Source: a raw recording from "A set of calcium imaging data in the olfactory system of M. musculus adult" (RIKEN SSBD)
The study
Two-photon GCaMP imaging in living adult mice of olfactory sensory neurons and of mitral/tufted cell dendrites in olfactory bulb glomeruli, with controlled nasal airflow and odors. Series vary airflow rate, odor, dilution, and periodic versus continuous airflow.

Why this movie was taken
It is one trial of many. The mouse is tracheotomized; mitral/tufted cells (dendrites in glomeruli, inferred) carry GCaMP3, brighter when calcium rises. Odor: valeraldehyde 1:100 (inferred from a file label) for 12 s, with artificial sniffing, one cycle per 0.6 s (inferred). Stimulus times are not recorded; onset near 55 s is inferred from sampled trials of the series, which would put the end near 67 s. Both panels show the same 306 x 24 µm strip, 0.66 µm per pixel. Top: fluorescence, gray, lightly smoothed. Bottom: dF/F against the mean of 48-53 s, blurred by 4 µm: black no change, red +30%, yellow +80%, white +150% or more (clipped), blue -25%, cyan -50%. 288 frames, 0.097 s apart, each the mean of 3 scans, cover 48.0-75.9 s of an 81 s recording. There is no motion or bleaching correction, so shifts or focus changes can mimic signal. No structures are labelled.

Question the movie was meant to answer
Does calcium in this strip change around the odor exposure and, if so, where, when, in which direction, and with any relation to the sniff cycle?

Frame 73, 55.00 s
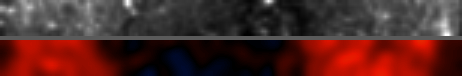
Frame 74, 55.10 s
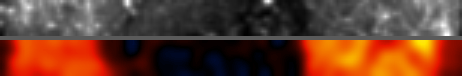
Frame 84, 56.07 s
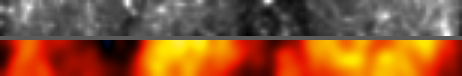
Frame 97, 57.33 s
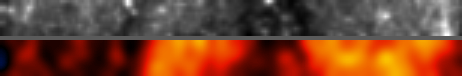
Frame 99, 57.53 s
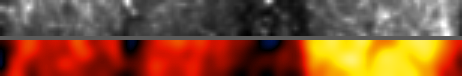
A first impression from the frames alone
The tuft's sniff phase seems to follow the type of input, not the size of the response. Seen, from the timings in the notes: during odor the first tuft peaks with the second glomerulus, earlier than its resting rhythm, and keeps that early phase while its peaks shrink from about 57% to zero. After the odor its rhythm returns late. If the clock of the excited groups is carried forward at 0.6 s, its highs near 69.3, 69.9, 70.5, 71.1 and 71.7 s fall close to where the third group would have peaked. Established: stronger sensory drive generally shortens response latency. Inference: strength alone would predict later peaks as the odor response faded, and that did not happen. Separate odor-driven and air-driven inputs with their own phases, or a circuit reset by the odor, fit better.

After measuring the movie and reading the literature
One glomerulus's sniff rhythm returns late after odor
In one trial, one patch of smell-processing dendrites pulsed with each artificial sniff, pulsed about 0.1 s earlier while an odor was present, and in 11 of 12 cycles after the odor came back about 0.2 s later than before, which pulse size alone does not explain.

Tests the claim needs but that cannot be run here: an airflow record, clean-air trials of equal length, other concentrations and replicate trials. This is one tuft in one trial; the cause is untested.

The strip holds three responsive territories. The left tuft pulses clearly with each artificial sniff in clean air, brightens when odor arrives near 55 s, and is suppressed below rest from about 59 s. The middle and right groups have weak clean-air rhythms and are driven strongly until about 67 s.

The timing is mostly in the pixels. The right group's odor rhythm gives a sniff period of 0.6008 s, tight enough to carry across the gap. On that clock the left tuft peaks near 0.04 s in 11 of 11 cycles before odor, near 0.52 s in 9 of 9 early odor cycles, and near 0.23 s in 11 of 12 cycles after odor. It is 0.125 s early during odor and 0.195 s late afterwards, and that late phase matches the middle group's carried-forward timing.

Against the reader: while the odor peaks fade, the tuft slides about 0.04 s later relative to the right group, and only 4 of 8 late-odor cycles keep the early phase; by then stray light from the right group makes the phase unreliable. The reader named such a delay as a refutation; it is present but small. Separate inputs with fixed phases also fail, since clean air has two phases.

Size alone still fails. Oscillations of 0.06-0.08 dF/F peak near 0.53 s during odor but near 0.23 s afterwards, and the late rhythm fades to 0.02 without moving later.

Could the pump have shifted? During odor, possibly: the right group advanced too, by 0.081 s, so about two thirds of the early shift may be shared. After odor, unlikely: the right group returns to -0.019 s [-0.061,0.027] of its old phase. The middle group is too weak to decide.

Could processing have produced it? Three-scan averaging and the excerpt apply equally to all epochs, and a constant delay cannot move one epoch against another. Both panels agree, and so do pixels with stable and with changed brightness. Focus drift is therefore unlikely; residual odor remains possible.

Best reading (inference): odor input arrives at a different sniff phase, and the excitation and suppression leave temporary inhibition or adaptation that delays the returning rhythm.

Odor-evoked phase shifts are known. The nearest paper I opened, PMC7378796, reports odor-advanced, rate-graded spikes. The probable source, Iwata et al. 2017, could not be opened. Only the late post-odor phase is left as possibly new.

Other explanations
1. Airflow timing or waveform change at the valve. For: R also advances, -0.081 s, and returns +0.062 s, so a shared shift could produce about two thirds of L's -0.125 s; M, -0.030 [-0.070,0.009], fits this only partly. Against for the post-odor delay: R before to after is -0.019 [-0.061,0.027], excluding L's +0.195; M is +0.062 [-0.065,0.168], too loose to add much. Likelihood: about 30% for the advance, about 10% for the delay.

2. Wrong period. A 0.195 s shift over about 33 cycles needs about 0.006 s error; the R fit allows under 0.001 s. Under 3% without a clock jump.

3. Weaker input gives later peaks. For: post amplitude is below pre amplitude, and fading odor peaks do slide later. Against: post amplitude falls from 0.072 to 0.023 without further delay; odor peaks of 0.058-0.084 lie 0.3 s from post peaks of similar size. About 10% as sole cause, 40% as contributor.

4. Focus drift to other dendrites. For: L image correlation before/after is 0.83, 0.92 when realigned. Against: brightness-stable and changed pixels give the same three phases; phase is uniform. About 5%.

5. Light from R leaking into L late in odor. It makes late-odor L phases (4 of 8 ambiguous) unusable. It cannot make the post-odor rhythm, as R is then weak and at another phase.

6. Residual odor after closure. PMC6597857 reports small transients of this kind. Not excluded, though the late phase lasts to about 75 s. About 15%.

7. GCaMP3 kinetics: poor fit, since before and after share brightness but not phase.

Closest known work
Nearest opened: PMC7378796. Same: odor advances putative mitral-cell spikes, 268.6 to 206.7 ms in anesthetized mice. Differs: advance is graded with evoked rate, by electrophysiology; the passages read describe no post-odor phase. What is left as new is only the late phase after odor, in 1 tuft of 1 trial.

Probable source, Iwata et al. 2017 (no PMC id found, not opened; identified from reference lists). Same, from recalled abstract: odor shifts the sniff phase of M/T glomeruli, phase is steadier than amplitude, air and odor drive are distinguished. May differ: the late post-odor rhythm.

PMC8059884 (opened). Same: glutamate input to M/T dendrites varies in latency and adapts or is suppressed across sniffs. Differs: no clean-air phase before versus after odor in the passages read.

PMC6597857 (opened). Same: artificial inhalation, M/T imaging, inhalation-linked suppression, transients after odor from incomplete clearance. Differs: no lasting post-odor phase delay in the passages read.

PMC3027679 (opened) and PMC3432043 (opened): airflow or excitability shapes bulbar rhythms; no match on post-odor phase in the passages read.

PMC5179112 (abstract only): even without odor, sniff-timed excitation is followed by inhibition.

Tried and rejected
Wrong period: free-frequency fits and fixed periods of 0.600-0.603 s do not remove the late phase. Clock jump at offset: tested with weak R and M rhythms against 37 other frequencies and by bootstrap; R excludes it, M does not decide. Motion, duplicate frames, structure; the first motion script failed on a library argument and was rerun. Plane change: stable versus changed pixels. Display processing: gray and dF/F panels agree, though both come from the same recording. Mixed phases inside L: blocks uniform. Leakage of R, and a fixed clean-air vector plus one odor vector: the added component wanders from 0.44 to 0.30 s, so that model fails. Not runnable: airflow record, clean-air trial, concentrations, replicate trials.

